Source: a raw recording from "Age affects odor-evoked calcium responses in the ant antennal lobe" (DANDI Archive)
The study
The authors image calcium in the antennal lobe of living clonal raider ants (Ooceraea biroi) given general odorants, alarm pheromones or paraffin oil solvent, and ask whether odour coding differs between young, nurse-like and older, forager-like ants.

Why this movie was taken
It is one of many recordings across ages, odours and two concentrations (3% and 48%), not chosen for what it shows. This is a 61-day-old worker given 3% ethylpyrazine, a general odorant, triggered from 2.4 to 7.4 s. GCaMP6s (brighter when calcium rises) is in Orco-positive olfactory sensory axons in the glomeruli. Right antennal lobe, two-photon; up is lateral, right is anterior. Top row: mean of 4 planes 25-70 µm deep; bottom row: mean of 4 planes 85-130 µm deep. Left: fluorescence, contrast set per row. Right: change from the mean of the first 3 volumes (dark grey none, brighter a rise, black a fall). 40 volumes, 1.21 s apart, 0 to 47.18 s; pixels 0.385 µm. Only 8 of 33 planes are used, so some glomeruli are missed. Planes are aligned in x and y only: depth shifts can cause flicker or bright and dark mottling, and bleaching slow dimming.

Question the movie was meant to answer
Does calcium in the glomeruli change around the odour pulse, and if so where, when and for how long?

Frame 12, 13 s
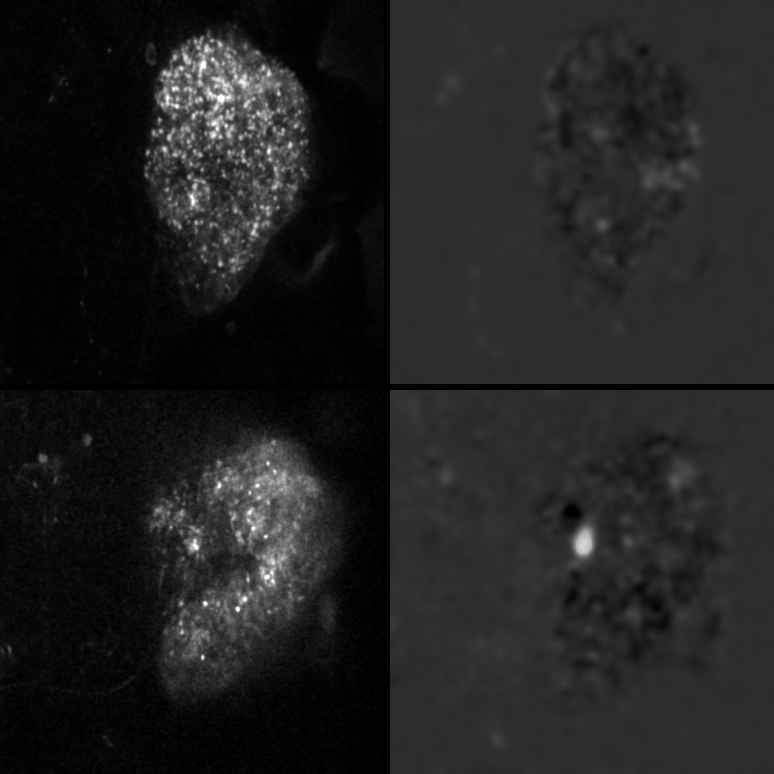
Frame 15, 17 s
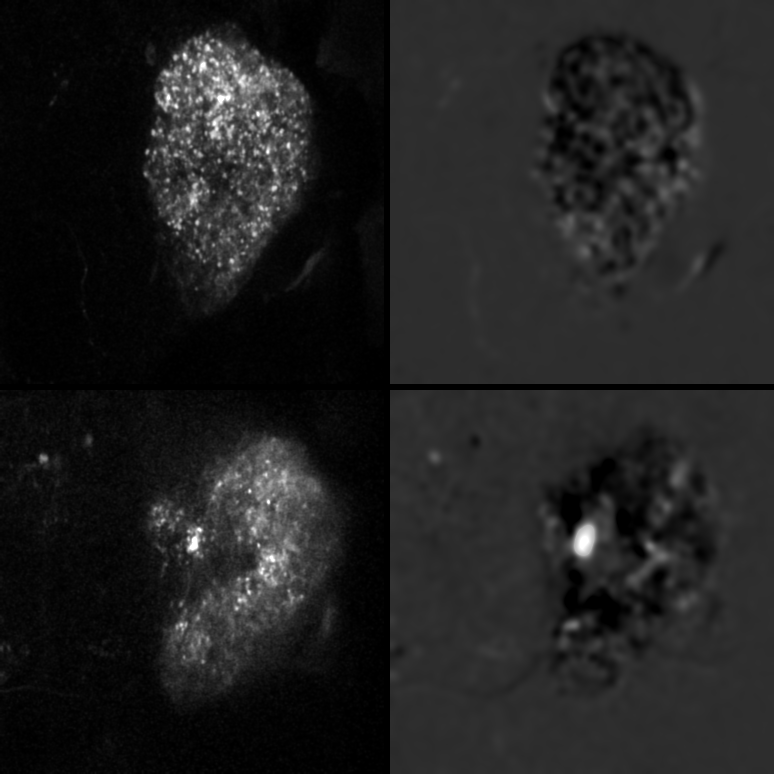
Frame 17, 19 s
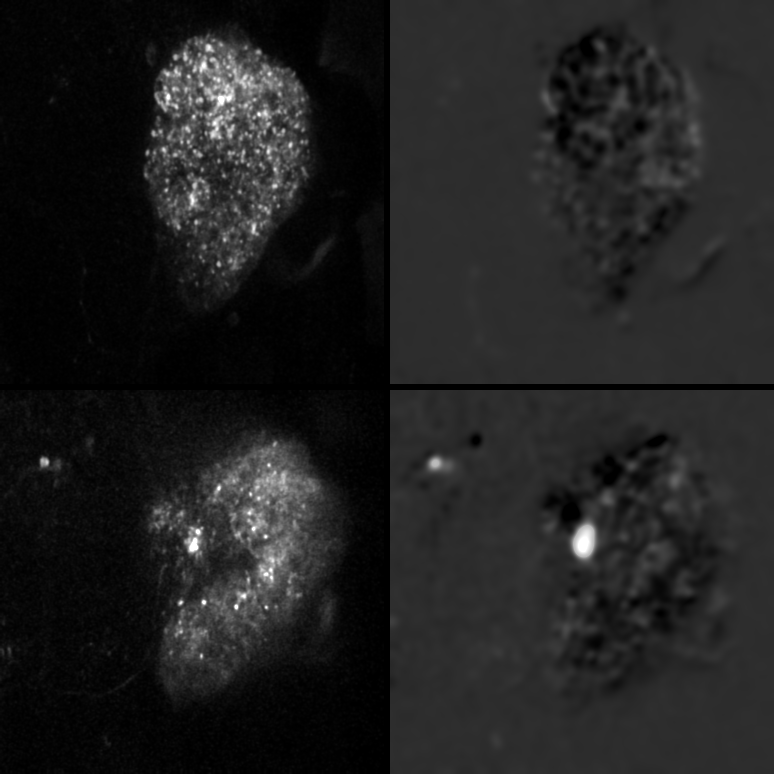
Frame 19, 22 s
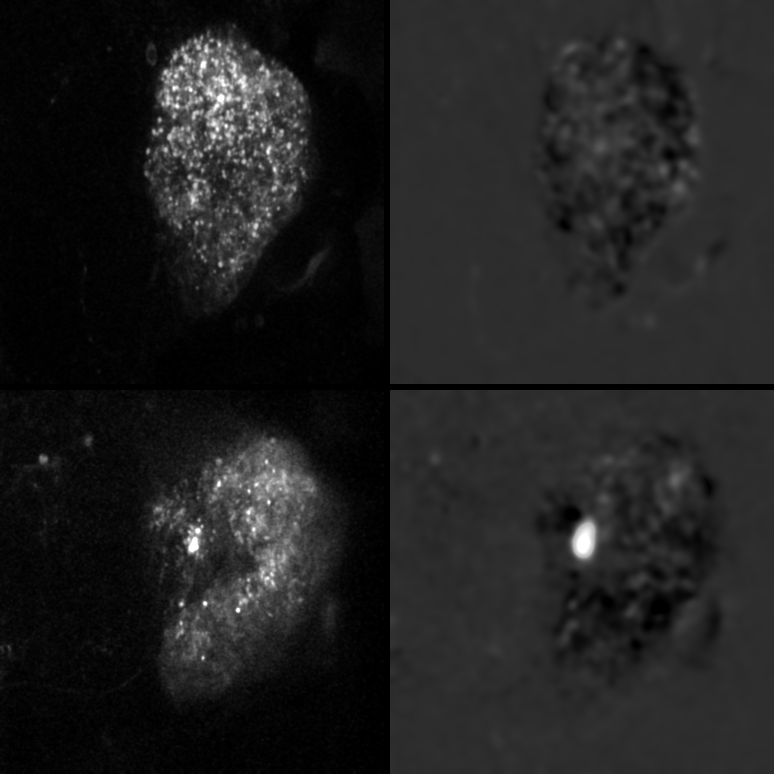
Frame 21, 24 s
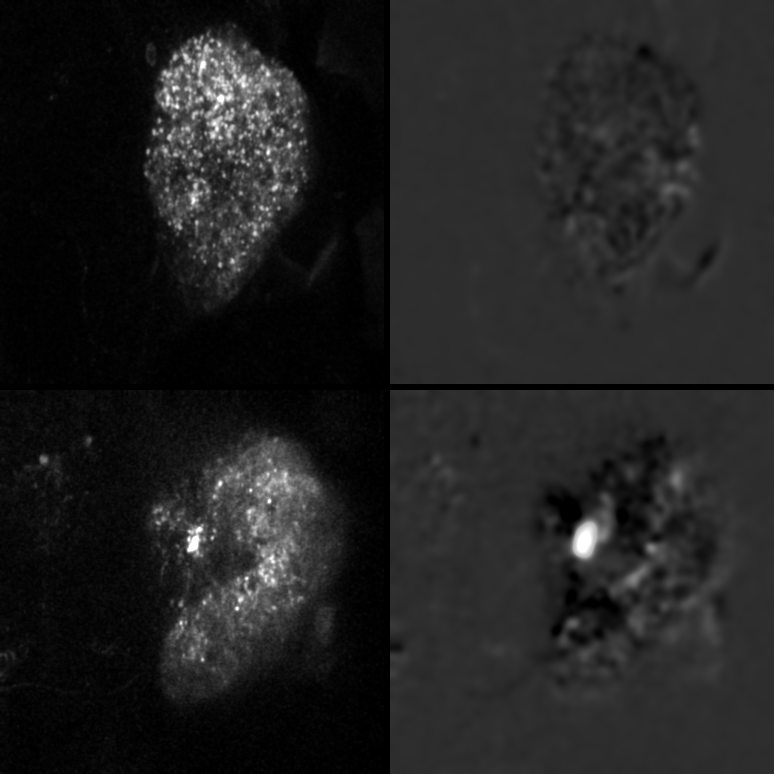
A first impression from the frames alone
One glomerulus switches on after the odour trigger has ended and stays active for at least 36 s. Frames and notes: the site is not raised at 10 s, is up about 40% at 11 s, roughly doubled at 12 s, about 3.3 times rest at 21-24 s, and still 2.0-2.4 times rest at 47 s. It keeps its site through every tissue shift, so depth change does not explain it. Established: GCaMP6s decays over seconds at most, so one short burst should have faded. Inference: these axons keep firing, through spontaneous long bouts, lingering odour or self-sustained depolarisation. The notes say that in this ant's other ethylpyrazine trial the site was already bright at the start, and that it also rose with propionic acid, which fits a glomerulus with odour-independent or broadly triggered long active states.

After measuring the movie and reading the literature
A smell-sensing spot stays lit 36 seconds
In one film of one ant, a small spot of smell-nerve endings brightened at the time odour responses are expected and stayed bright to the end of the film, but it did not do the same in the ant's other trial with that odour, so its cause is unsettled.

What is missing comes first. Whether odour caused this event needs solvent trials, the order of trials and repeats from a recovered baseline. None could be tested, and the one same-ant repeat of the odour did not reproduce it.

The event itself is real, and it is one event in one of six movies. A compact patch of sensory-axon terminals in the deep, posterior lobe is flat for nine volumes, rises to 1.5 times rest at 10.9 s and 2.35 times at 12.1 s, reaches at least 3.9 times near 24 s, and is still 2.2-2.5 times rest at the end. None of 530 control spots changed more than 1.30-fold late versus early, and the rest of the lobe looked alike across the step. Depth shifts after frame 26 blur the decay. The panels average 4 planes each, which would dilute rather than create a local rise, but single planes are needed to exclude a structure moving into view completely.

The first reader's claim that onset follows the odour is misleading. The authors take baseline from frames 1-5 and response peak from frames 9-14, with a 3 s delivery delay. Onset at frame 10 is where a response is expected, although a random onset would land there about 15% of the time. A weak anterior site also rises and stays up in both ethylpyrazine trials of this ant and not with propionic acid. That supports a lasting response to ethylpyrazine, but the site was found by search, its rise here is under 20%, and comparable slow rises appear in an alarm-pheromone movie where the lobe dimmed. A larger rise in another ant coincides with a probable depth shift and is not counted.

The strong site's history cuts the other way. It starts bright in both other movies of this ant; it falls with ethylpyrazine and rises about 1.4-fold with propionic acid. That may mean a lasting state independent of odour, residue of an earlier odour, or a different imaging depth. I put a slow odour response at about 50% and an odour-independent state at about 32%. Continued firing is inferred: GCaMP6s fades in seconds (established knowledge), but lasting receptor current or slow calcium clearance is not excluded.

The source passages read do not describe this plateau. The nearest paper opened shows minutes-long firing of fly receptor neurons after half-second pulses and mentions pyrazine ligands. At most, this is one candidate ant example of a known kind. Tracing both sites through all 21 odour trials and the paraffin oil trial, plane by plane and in order, would settle it.

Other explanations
1. Odour-independent or only loosely triggered long active state (about 32%). For: site/lobe ratio 0.95 before the pulse here but 2.3 and 2.2 at the start of the two other same-ant movies; site/neighbouring cluster 0.79, 1.47 and 2.78 (first over frames 1-8, the others whole-movie means). Against: onset in the response window; the bright starts may instead be a different imaging depth (the authors re-set volume position and laser power between trials), residual response to an earlier odour, or steady brightness.
2. Odour lingering on the antenna or in the air path (about 10%). Cannot be separated from a lasting response: no odour concentration record.
3. Calcium overload or damage of a few axons after dissection (about 4%). Against: partial decay, unchanged place.
4. Depth shift or imaging artefact (about 4%). Against: control spots and lobe correlation at the step. Not fully excluded without the single planes.

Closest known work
Nearest opened: PMC4735300 (Boyle 2016, passages). Drosophila receptor neurons fire for minutes after 0.5 s of some odorants, which the authors liken to pyrazine ligands. Same: Orco-type neurons outlasting a brief pulse. Differs: fly, spikes, other odorants, shown to be odour-evoked. Left as new: only one example in an adult ant, with odour cause unproven.
PMC5960692 (Lüdke 2018, passages): prolonged calcium responses in fly receptor axons; in most glomeruli positive responses reach baseline within the 20 s recording, shorter than here.
PMC11265976 (source, opened): slower decay for 3-hexanone only.
PMC13733831 (abstract only, opened): spontaneous calcium events in smell neurons of this species, in pupae.
Not opened: Montague et al. 2011 ('some supersustained'; only its citation seen; PMC3116233 as printed there), probably the closest; PMC6581506 (abstract), fly axon calcium sustained on long timescales. Hart 2023 was tried under a remembered id and not found.

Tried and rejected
Depth movement as main cause: not supported. Averaging: each panel is a mean of 4 of 33 planes, so it dilutes a local change and cannot create a 3.5-fold one unless a bright structure moves into one plane; single planes were not available. I measured the fluorescence panel, so the dF/F display and its 3-volume baseline did not produce it. Clipping hides amplitude only. Excerpting: the 47 s clip cuts off the end of the event, so duration is a minimum (about 36 s).

Withdrawn from my first draft: repetition in another ant. An anterior edge site there rises to about 1.8-2.2, but other regions darken strongly at about the same time (frame 12), so depth shift may explain it. Also against ethylpyrazine specificity: the same search found slow lasting rises of 1.13-1.26 in the young ant given an alarm pheromone, where the lobe dimmed to about 0.8, so lobe normalisation alone can make such values. The third ant given ethylpyrazine gave only 1.08-1.15, no clear case. A late rise near the site in the propionic acid movie is noisy and not used as evidence. Similarly placed bright spots in three other ants are of unproven identity and not counted.

